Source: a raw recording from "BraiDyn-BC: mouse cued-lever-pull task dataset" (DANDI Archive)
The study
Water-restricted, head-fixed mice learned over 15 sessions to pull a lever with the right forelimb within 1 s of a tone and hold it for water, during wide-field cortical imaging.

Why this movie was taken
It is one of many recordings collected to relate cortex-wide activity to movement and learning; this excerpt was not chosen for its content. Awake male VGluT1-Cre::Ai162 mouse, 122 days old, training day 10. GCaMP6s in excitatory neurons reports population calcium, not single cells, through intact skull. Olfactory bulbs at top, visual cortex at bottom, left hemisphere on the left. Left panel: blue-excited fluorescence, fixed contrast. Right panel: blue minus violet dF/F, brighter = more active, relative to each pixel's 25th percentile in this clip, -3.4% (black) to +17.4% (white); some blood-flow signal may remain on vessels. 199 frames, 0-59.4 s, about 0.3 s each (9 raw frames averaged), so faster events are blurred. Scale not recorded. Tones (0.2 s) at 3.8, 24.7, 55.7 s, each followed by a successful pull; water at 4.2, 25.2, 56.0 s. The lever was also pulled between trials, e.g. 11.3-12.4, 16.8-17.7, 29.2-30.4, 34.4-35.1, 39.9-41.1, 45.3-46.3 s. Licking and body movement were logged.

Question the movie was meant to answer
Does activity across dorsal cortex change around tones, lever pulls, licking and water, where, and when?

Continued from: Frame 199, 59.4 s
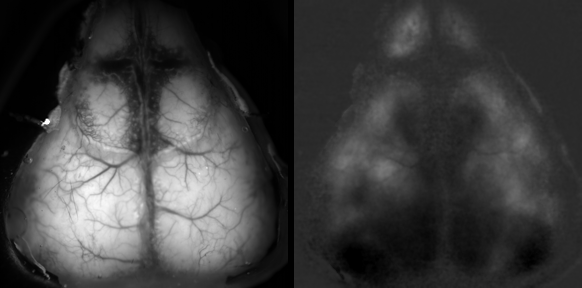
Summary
Dorsal cortex works here as several loosely coupled systems. Sensorimotor cortex, active in both hemispheres, repeatedly switched on around lever pulls, with or without tone and water. Rewarded trials (3.8, 24.7, 55.7 s) and uncued pulls (11.3, 16.8, 29.2, 34.4, 39.9, 45.3, 50.6 s), all with licking, recruited lateral frontal and somatosensory areas, usually with medial frontal cortex low. Brief pulls without logged licks (19.2-20.1, 47.1 s), at high body load, instead went with medial somatosensory and posterior activity, probably posture, while lateral frontal cortex was low or falling. A compact left focus, plausibly forelimb cortex receiving right-paw feedback, stood out in several pulls (17.4, 35.4 s) but not all; the right side matched or exceeded it at 29.4 s. Frontal cortex often faded before somatosensory cortex, as expected if body feedback outlasts motor drive, though not at 28.5 s.

Visual cortex followed its own course, with a bilateral, right-dominated event at 40.5-42.6 s, paired surges at 0.6 and 45.3 s and deep suppression by 59.4 s. The olfactory bulbs also varied separately, perhaps with sniffing. Slow sensor decay smoothed every fall.

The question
Partly. Activity clearly changes around movement: lateral frontal and somatosensory cortex rise within about 0.5 s of pulls (11.7, 17.4, 29.4, 56.1 s), sometimes earlier, with licking (28.8 s) or before either (39.0 s). Forelimb-area activity follows body load (r about 0.85 in 2-s means); lateral visual cortex hardly does (about 0.3). The late peaks after water (6.0-6.3, 27.0, 58.2 s) each coincide with a second pull, so none can be assigned to water.

Uncued pulls show that neither tone nor water is required. Licking alone may suffice: in another session of this mouse (day 3), tones answered by licks without a logged pull recruited much the same areas, sometimes including the left focus. Tone, pull, lick and water fall within about 0.6 s, so their effects overlap. Posterolateral margin patches at 56.4-57.0 s may be auditory, but similar signals also appeared with some uncued pulls. Three trials cannot show learning.

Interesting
1. Visual cortex changes largely independently of the pulls: foci precede tones while body load is low (0.6, 54.3 s), one hemisphere can dominate, and the sites active before the third trial become the darkest at 59.4 s. This could mean spontaneous or visual drive followed by reduced firing or delayed blood absorption. I am confident of the pattern, not the cause. Darkness, eye tracking and haemodynamic-corrected imaging with electrophysiology would test it.

2. The sinus and its veins flash near most movement onsets, often before cortex brightens (11.1, 16.8, 45.0 s) and before any logged pull at 38.4-38.7 s. Raw fluorescence brightens along the vessels with almost no image shift, so they probably hold less absorbing blood. Draining veins lose blood early when mice run (PMC11931294); bracing might squeeze them. I am moderately sure, since axial motion cannot be excluded. Full-rate violet images and a GFP control mouse would test it.

3. Posterolateral bands, in posterior barrel or neighbouring auditory-association cortex, often strengthen with the olfactory bulbs after pulls (18.3, 30.6, 46.8 s), perhaps through shared whisking and sniffing. Confidence is low, since they also dissociate (21.0 s). Whisker video, respiration recording and whisker trimming would test it.

